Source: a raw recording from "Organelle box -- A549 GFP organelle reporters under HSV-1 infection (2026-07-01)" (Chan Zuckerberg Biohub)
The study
Live A549 human lung adenocarcinoma cells, each well carrying one GFP-tagged organelle marker, are left uninfected or infected with mCherry-tagged herpes simplex virus 1 (HSV-1) at MOI 3 and imaged on a spinning-disk confocal.

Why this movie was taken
It is one of 9 uninfected control fields (well A5) for the G3BP1 marker, for comparison with 16 infected fields (well B5). The collection pairs organelle reporters with label-free phase, a nuclear stain and a virus signal; this field was not chosen for any event. Four panels of one field: top left, GFP-G3BP1 (stress-granule marker), a maximum projection that may not span the cells' whole depth; top right, phase reconstructed from brightfield, one plane; bottom left, the virus's mCherry channel, one plane (no virus was added to this well); bottom right, Hoechst (DNA), one plane. Seven frames, at 0, 3, 6, 9, 12, 15 and 18 h after virus was added to the infected wells; 0.351 µm per pixel. Contrast is fixed, fluorescence is shown with gamma 0.7 and the brightest parts can saturate. Bleaching, drift and focus are uncorrected. Cells can move, divide or detach unseen between frames. Fields of one well may overlap.

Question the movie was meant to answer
Without virus, how do the G3BP1 signal, cell shape and number, and nuclei look over 18 h, and what, if anything, changes?

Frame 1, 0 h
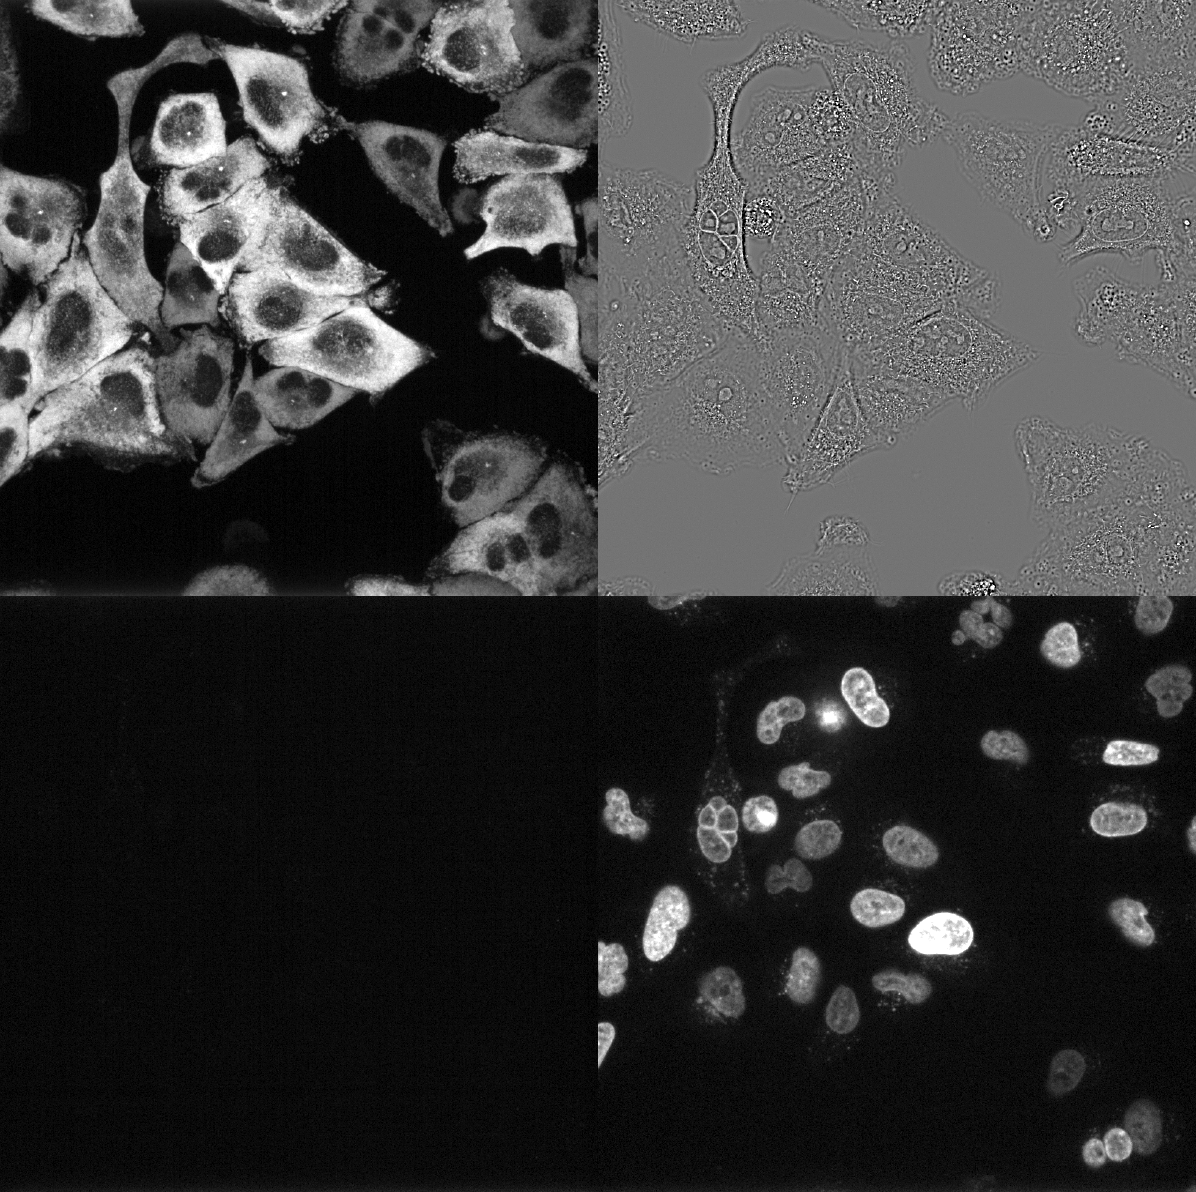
These A549 lung carcinoma cells carry GFP-G3BP1, an RNA-binding protein that is normally dispersed in the cytosol. From other work, when stress kinases such as PKR phosphorylate eIF2α and translation initiation stalls, G3BP1 binds the released mRNAs and condenses with them into stress granules. HSV-1 can trigger that pathway but also counters it, for example through its vhs RNase, which limits double-stranded RNA and PKR activation (PMC6821131), so this uninfected well shows how much G3BP1 condensation, cell loss and nuclear change occurs without virus.

At the start the cells are largely unstressed by this measure: G3BP1 fills the cytoplasm and is mostly excluded from nuclei, with no cell packed with granules. At least a dozen of the roughly 33 cells hold one small bright focus, often elongated or doubled, beside the nucleus or in its notch and within a paler zone of cytoplasm. That repeated, single position suggests a centrosome-associated structure more than scattered stress granules, though no centrosome marker tests it. Bead-like G3BP1 puncta fringe some cell margins; phase shows matching surface beads in places, so they are probably cytoplasm-filled blebs. Reporter level varies widely between neighbours, probably reflecting unequal expression and cell thickness.

The cells are spread in subconfluent islands with open space to grow into. Many nuclei are lobed or multiple, and one elongated cell packs several DNA compartments together, suggesting earlier faulty divisions, as expected in an aneuploid tumour line. Two compact, intensely Hoechst-stained bodies coincide with rounded, granular material in phase, probably dying cells. The virus channel is dark, as expected.

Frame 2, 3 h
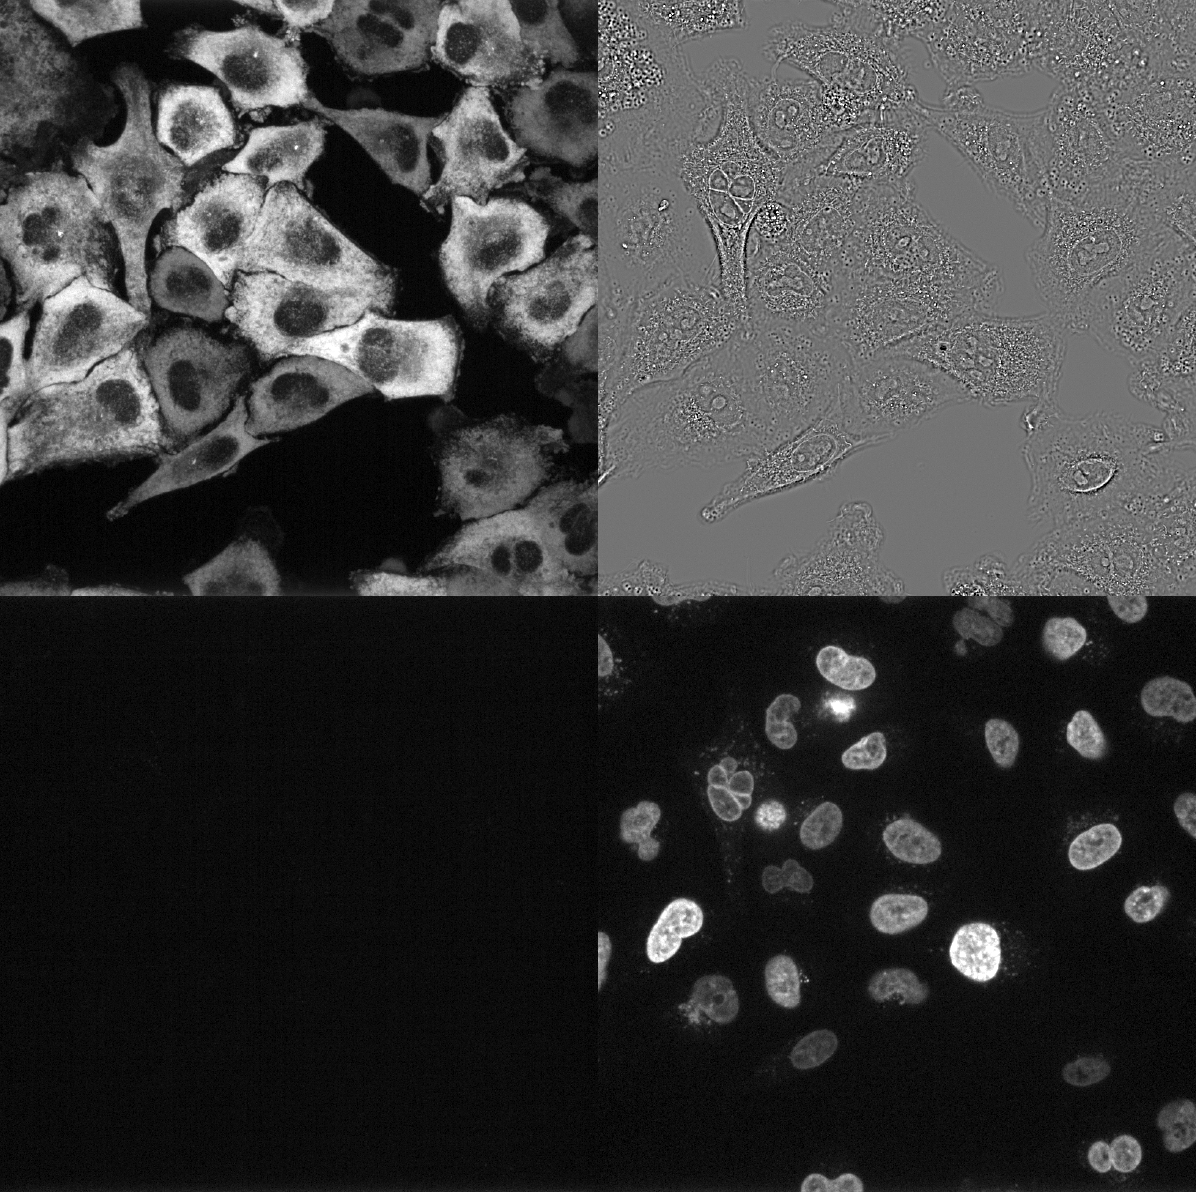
The uninfected cells are moving and respreading without a stress response: G3BP1 stays diffuse and cytoplasmic, and no cell becomes filled with granules. Single juxtanuclear foci persist in several cells, including one that has shifted along the upper edge of the island, while others are no longer evident. Small isolated foci are therefore part of this baseline.

The cell with the brightest Hoechst signal has pushed into open space behind a broad front, its nucleus toward the rear, as in a polarised migrating cell. Its nucleus is rounder, while the G3BP1 void stays sharp, so its envelope is intact. The mottled chromatin now visible is weak evidence for mitotic entry, because the same nucleus was largely saturated at 0 h and its earlier texture was hidden. A spindly cell at the lower margin extends a long process, and the multinucleate cell has lost its long, arched extension but keeps its DNA compartments clustered, so it has survived and remodelled. A very large, weakly expressing cell has spread in from beyond the island at the upper left, so immigration as well as division can fill the field.

The two compact Hoechst-bright bodies persist, supporting dying cells or their debris. No division is captured.

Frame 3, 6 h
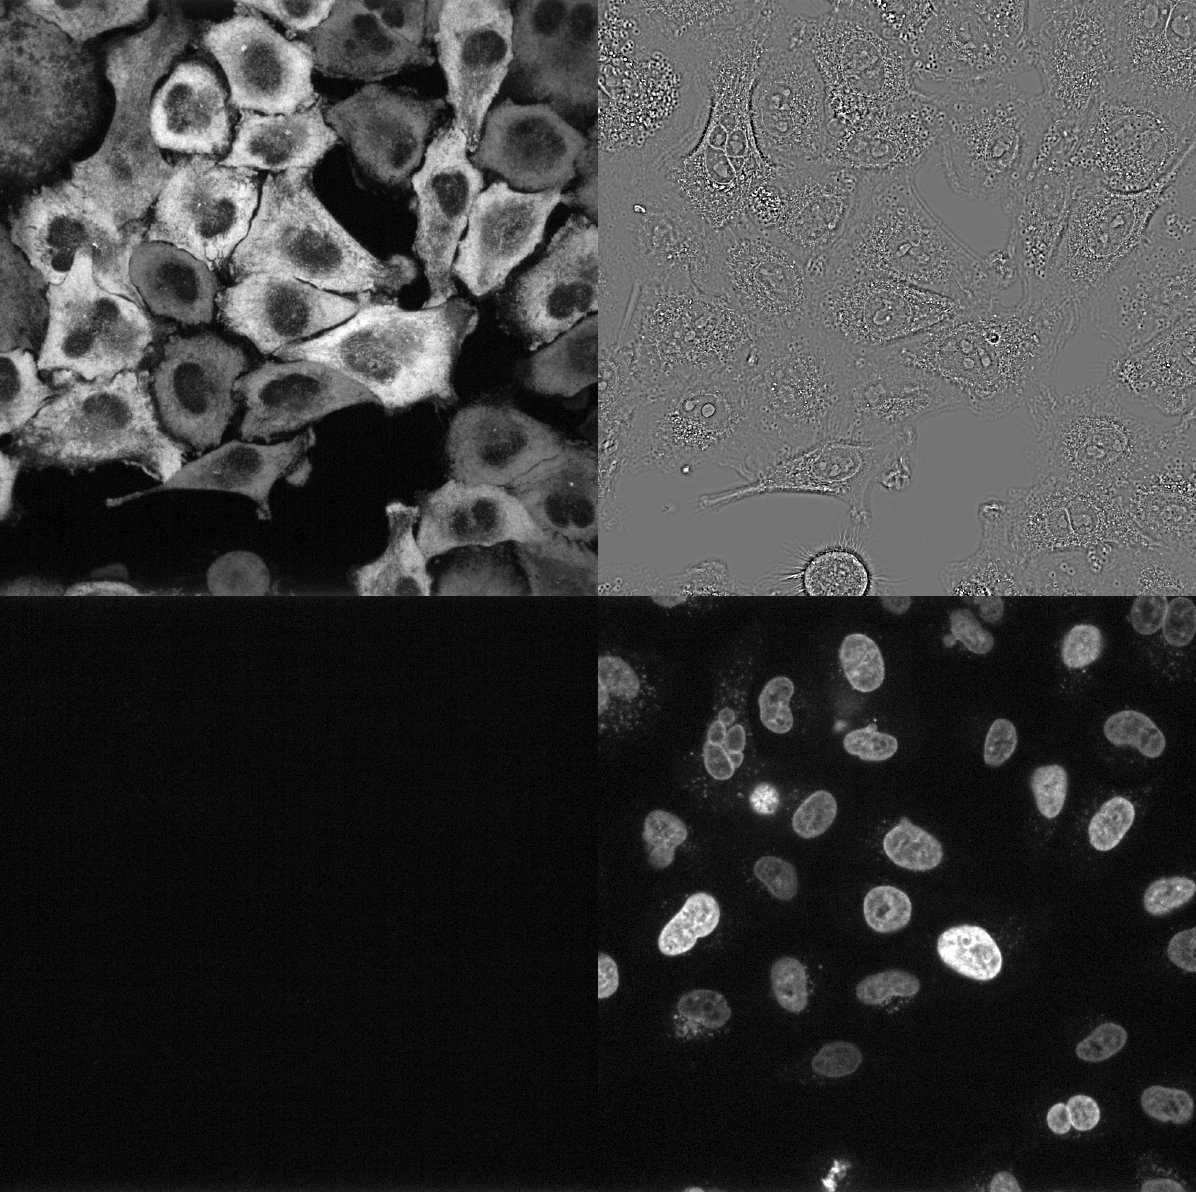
A cell at the lower margin has entered mitosis, the first division-related event here. It has rounded up while staying anchored by radiating retraction fibres, and its chromatin is compacted into an irregular, intensely Hoechst-stained mass, consistent with prometaphase or metaphase. G3BP1 now fills the cell without a sharp nuclear void, as expected once the nuclear envelope has broken down. It is probably the flat cell with the bilobed or paired nucleus seen there at 3 h, though a three-hour gap leaves that uncertain.

The brightest-Hoechst cell keeps an intact oval nucleus with nucleoli, so it remains in interphase. It is still spreading, while the spindly cell has several protrusions and the multinucleate cell has drawn in its lower tail and extends upward.

G3BP1 remains diffuse, with only isolated juxtanuclear foci, so neither motility nor mitotic entry has brought widespread granules. One Hoechst-bright body persists; the other has almost vanished, through dispersal or leaving the focal plane.

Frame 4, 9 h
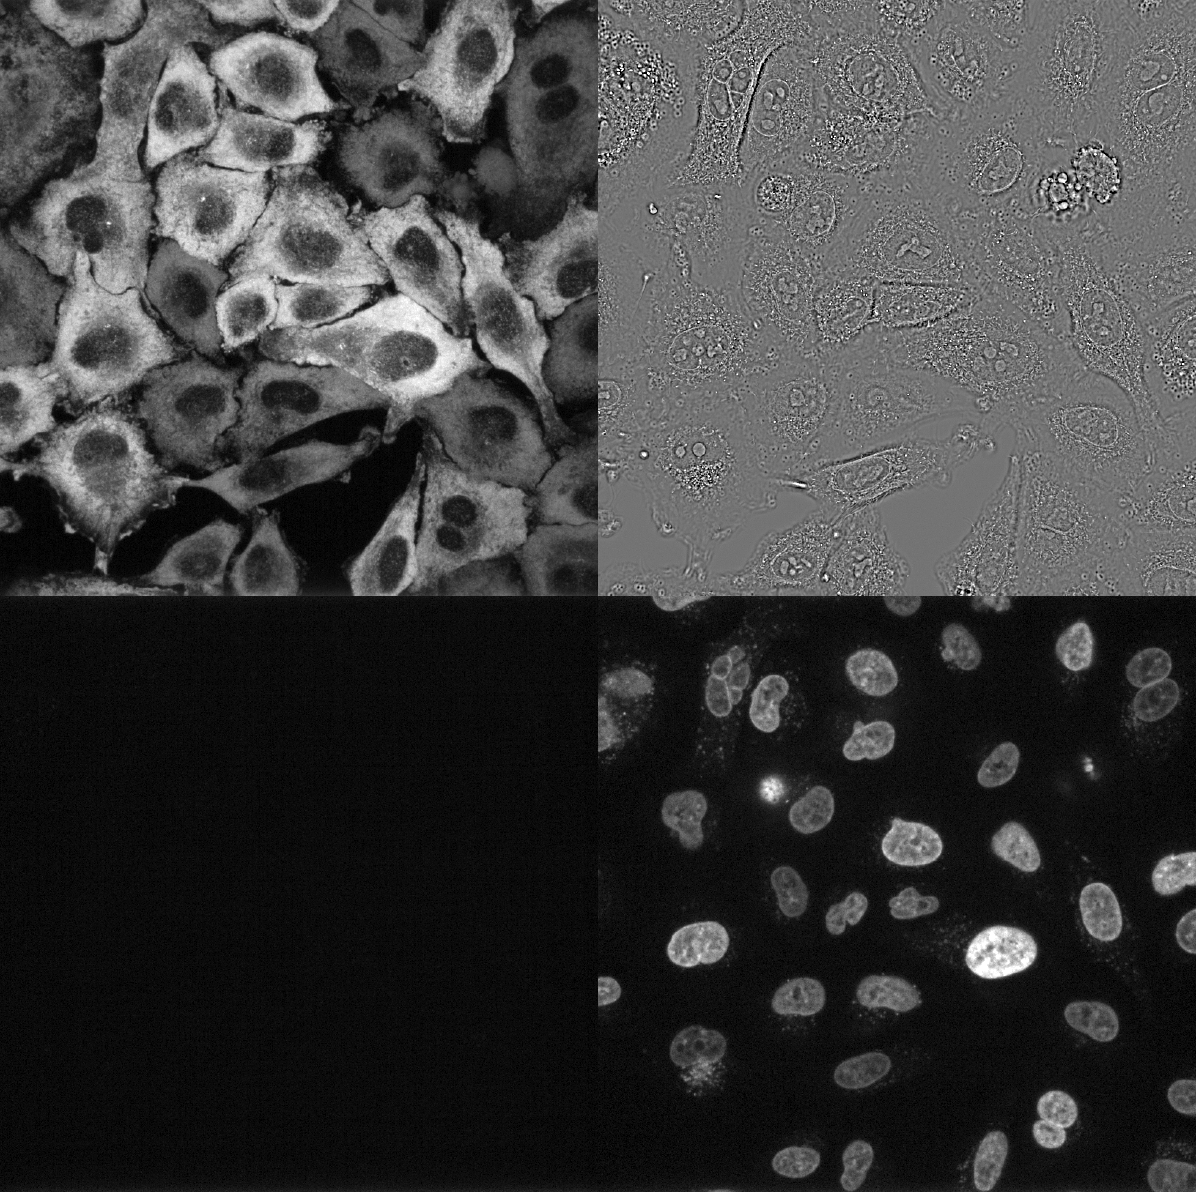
Two cells have divided and a third site shows either a division finishing or a death, so this uninfected population is proliferating. The rounded mitotic cell at the lower margin is replaced by two adjacent, respread cells with small nuclei, most simply its daughters. In the island's interior, the cell behind the brightest-Hoechst cell has given way to two small neighbours with small, lobed nuclei, probably recently reassembled after mitosis. G3BP1 is again cytoplasmic around nuclear voids in both pairs, with no granule-filled daughter, so mitotic exit restored its distribution.

Near the upper right, a flat, weakly expressing cell with a bean-shaped nucleus is gone. In its place two rounded, blebbing bodies sit side by side, with faint diffuse G3BP1 in both and tiny Hoechst-bright spots in the larger. The pairing favours a cell completing cytokinesis, when daughter surfaces often bleb, with most of its chromatin out of plane. Apoptosis could also bleb and fragment a cell, and this frame cannot exclude it.

Neighbouring cells have moved into the central gap and largely closed it. The brightest-Hoechst cell now carries its nucleus nearer its broad side and trails a tail. Isolated foci persist in a few cells without widespread stress granules.

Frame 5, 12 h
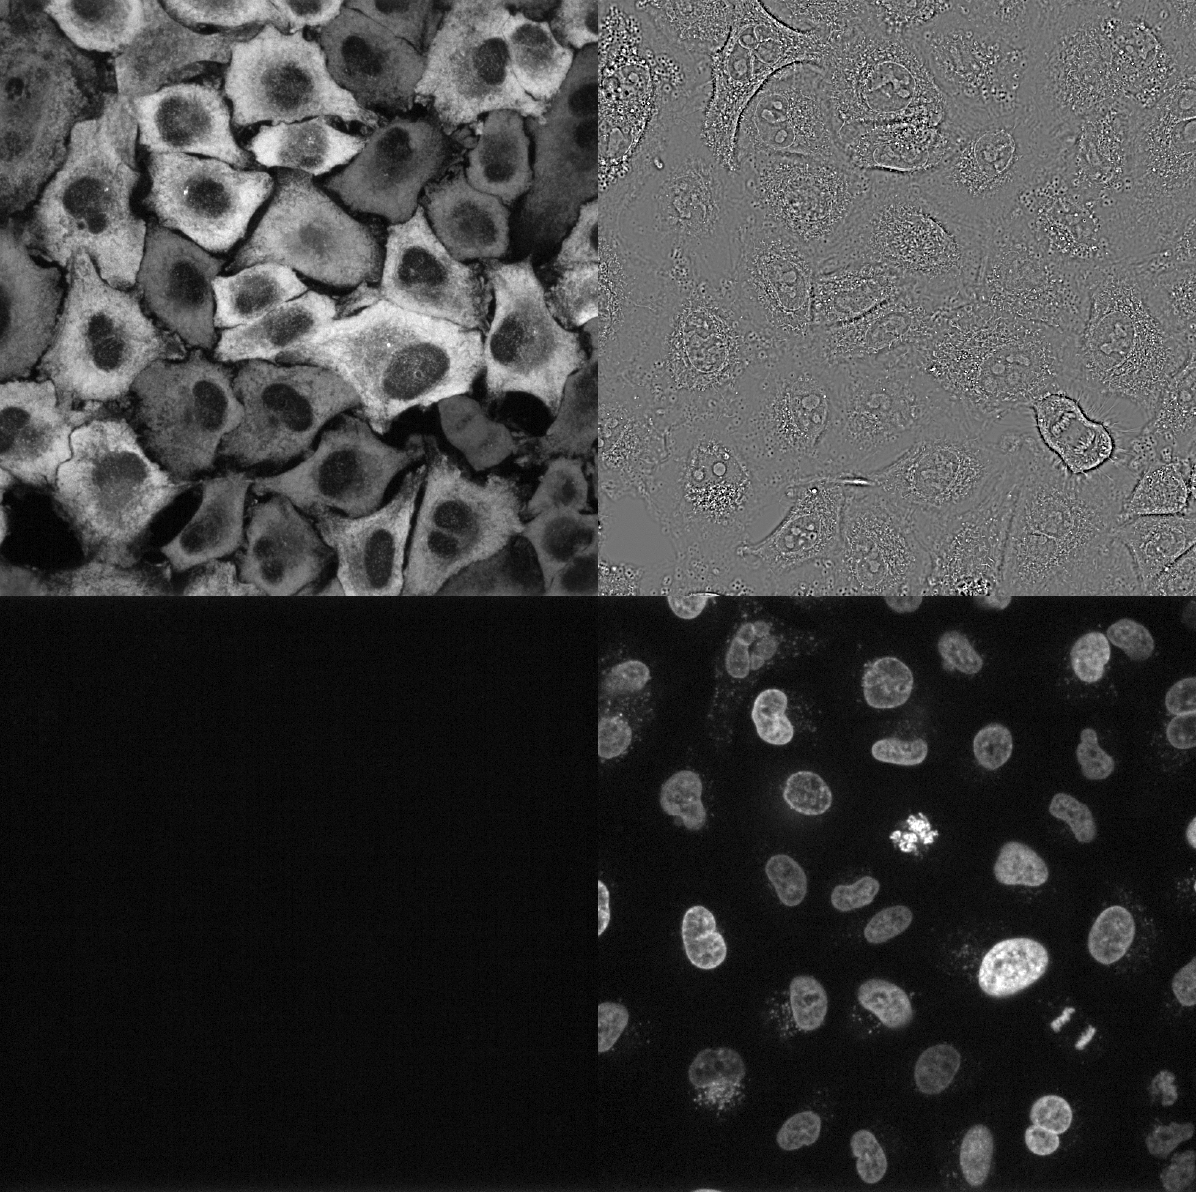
Proliferation now dominates: one cell is caught in anaphase and others are entering mitosis. Below the brightest-Hoechst cell, a rounded cell has separated its chromatids into two parallel plates, and its waist is starting to narrow for cytokinesis; it is most simply the flat, single-nucleus cell there at 9 h. In the interior, a still-spread cell has condensed its chromatin into intense clumps, and G3BP1 has partly filled its nuclear void, suggesting early prometaphase as the envelope opens. Beside it, the cell with the bright G3BP1 focus has gathered coarse chromatin patches along its nuclear rim while its void stays sharp, possibly prophase before envelope breakdown. None of these cells forms granules.

At the upper right, two small neighbouring cells with curved nuclei and similarly weak reporter expression occupy the site of the blebbing bodies, supporting a completed division there. A small pair at the lower right edge, with dim, lobed nuclei, is probably another recent division.

The spindly cell has broadened, helping to close the lower gap. G3BP1 stays diffuse, with only isolated foci, so entry into and passage through mitosis bring no visible condensation.

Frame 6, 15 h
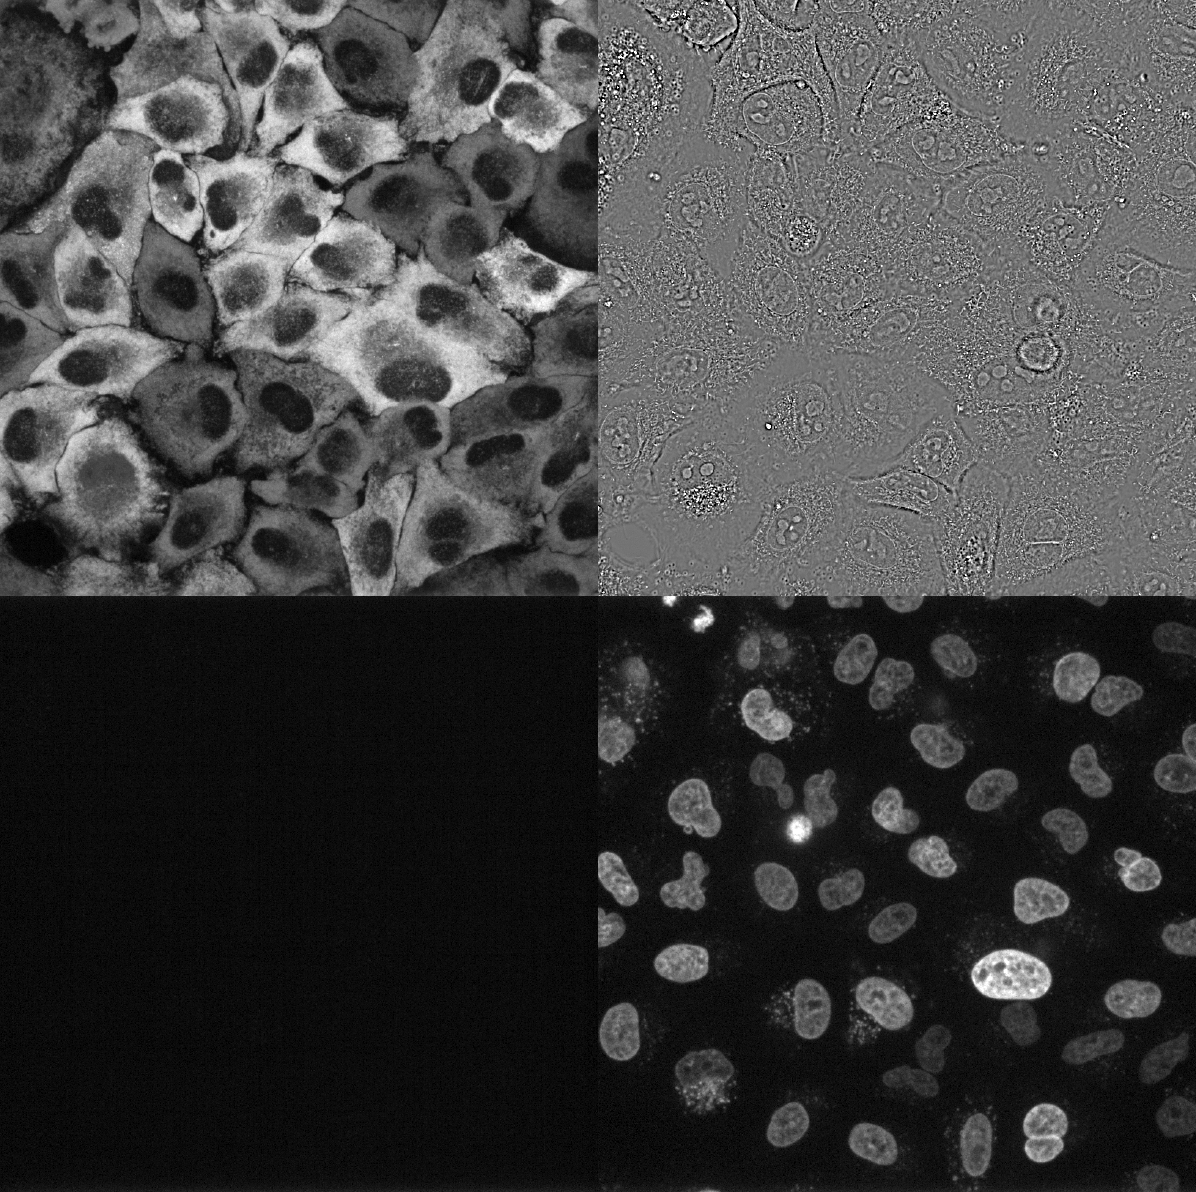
The uninfected population goes on dividing and packs into a nearly continuous sheet, covering about 97% of the field against about 60% at 0 h. The prometaphase cell in the interior has been replaced by two flat cells with indented nuclei, most simply its daughters. The neighbouring foci-bearing cell has also given way to a pair with lobed, dim nuclei, as expected if it was in prophase. Near the upper edge, a cell with a single large round nucleus is now two cells. The spindly cell of earlier frames is replaced by two small, touching cells with dim nuclei, probably its daughters. Flat, weakly expressing cells occupy the anaphase cell's site and probably include its progeny, though migration obscures the exact pairing. At the upper edge, a rounded, blebbing cell on retraction fibres holds compact chromatin, with a second bright mass at the frame border, so it is in mitosis and perhaps already separating its chromosomes.

G3BP1 is cytoplasmic around nuclear voids in these presumed daughters, and isolated foci persist without granule-filled cells, so neither repeated division nor crowding has triggered a visible stress-granule response.

A compact Hoechst-bright body within rounded, granular material lies between the former foci-bearing cell's presumed daughters. It resembles the dying body beside that cell at 9 h, so it may be the same one back in focus rather than a new death.

